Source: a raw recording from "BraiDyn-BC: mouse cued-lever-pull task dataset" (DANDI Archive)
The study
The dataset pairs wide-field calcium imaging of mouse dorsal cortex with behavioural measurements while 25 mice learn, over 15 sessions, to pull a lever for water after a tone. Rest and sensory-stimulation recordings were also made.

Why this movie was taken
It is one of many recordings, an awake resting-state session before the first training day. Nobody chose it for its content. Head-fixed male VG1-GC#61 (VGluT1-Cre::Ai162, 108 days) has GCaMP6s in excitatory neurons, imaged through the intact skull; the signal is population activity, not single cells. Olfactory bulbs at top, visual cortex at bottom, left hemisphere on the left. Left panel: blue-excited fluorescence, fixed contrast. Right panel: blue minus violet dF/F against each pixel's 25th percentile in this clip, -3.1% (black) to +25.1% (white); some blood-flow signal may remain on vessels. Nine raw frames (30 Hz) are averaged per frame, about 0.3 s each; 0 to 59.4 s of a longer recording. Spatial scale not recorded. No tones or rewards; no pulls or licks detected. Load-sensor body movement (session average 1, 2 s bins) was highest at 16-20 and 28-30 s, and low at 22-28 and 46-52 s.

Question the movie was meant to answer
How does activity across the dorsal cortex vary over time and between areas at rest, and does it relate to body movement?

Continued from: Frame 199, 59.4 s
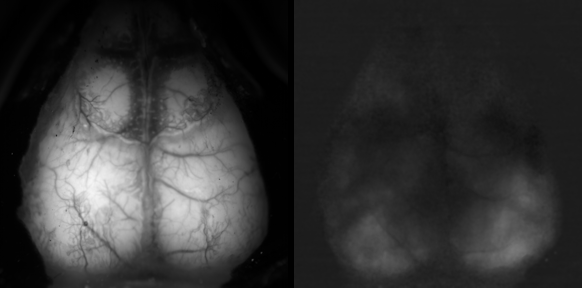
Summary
Excitatory neurons in the dorsal cortex form coupled areas that share thalamic, callosal and neuromodulatory drive, and GCaMP6s reports their pooled firing. Over one minute of rest this sheet never settled, moving among a few recurring, mostly bilateral patterns.

- Limb-trunk somatosensory: both central fields rose together around 6-9, 15.6, 17-20, 29-31, 34, 36, 44-45, 53-56 and 57.6 s. Visual cortex followed near 18-20, 31 (mainly left) and 54.6 s, led at 5.4 s, rose with them at 44.1 s, and stayed quiet at 36.3 s.
- Visual: surges came at 5.4 s with midline areas, 23.1 s with frontal motor cortex, and 44.1-44.7 s along the posterior margins. Smaller foci often appeared in one hemisphere only.
- Frontal: motor cortex peaked near 12.6, 23.1, 38.7-39.0 and 48.6 s, all in low-movement bins and with central somatosensory cortex low or unchanged.
- Troughs: anterolateral cortex, probably orofacial, whisker and forelimb fields, fell low on both sides near 0-2, 10.5-11.7, 22.8-24.9, 35.1 and 51.9 s.

Many transitions took under a second, favouring changing neuronal drive, although motion and blood signal contribute to some of them.

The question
The movie answers both halves, the second as a correlation only. Activity varies strongly between areas and over time: somatosensory cortex is below baseline at 0.0 s but about 20% above it at 30.3 s, anterolateral cortex is deeply low at 24.0 s, and visual cortex dominates at 5.4 and 44.1 s. Matching areas usually change together across hemispheres (r about 0.97 for limb-trunk and parietal fields, 0.94 frontal, 0.86 anterolateral), visual cortex least reliably (0.77).

Body movement is followed closely by limb-trunk cortex: averaged in the same 2 s bins, r = 0.74, with 7.5% activity in bins at or above the session mean and 0.4% in bins below half of it. Every large limb-trunk rise falls in or beside a bin of raised movement, including 6-8 s (2.4 times average), 44-46 s (2.0) and 54-56 s (2.3). Visual cortex is only weakly related (about 0.2) and frontal motor cortex slightly opposed (about -0.3); the 23.1 and 48.6 s events need no large movement. A rest recording from another mouse shows the same limb-trunk link (about 0.65) without a visual or frontal one. In other mice, running likewise raises limb sensorimotor cortex strongly and primary visual cortex weakly (PMC5883328). One minute of 2 s bins cannot establish order or cause, and midline vessel signal also follows movement, so some motion or blood contribution remains.

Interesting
1. The visual hemispheres trade dominance. The left leads at 54.9 s and the right at 58.2 s, while limb-trunk fields stay paired. Visual cortex may receive separate eye input or generate local events. The asymmetry is clear, its cause unknown. Test with pupil and eye tracking, darkness, or callosal silencing.

2. The visual centre and margins separate. The centre of both visual fields drops below its surround at 23.7 s, and after the 54.9 s surge the left centre falls to about half of its posterior margin. Primary and higher visual areas, or different retinotopic zones, may be recruited independently. Moderately sure, since blood signal could contribute. Test with retinotopic mapping and improved haemodynamic correction.

3. Anterolateral cortex repeatedly goes quiet on both sides. It is lowest near 24.0 s and needs no large body movement to recover. Pauses in whisking, licking-related or thalamic drive, or active inhibition, could explain this. The repetition is fairly certain, the mechanism speculative. Test with face video, thalamic recordings and interneuron imaging.

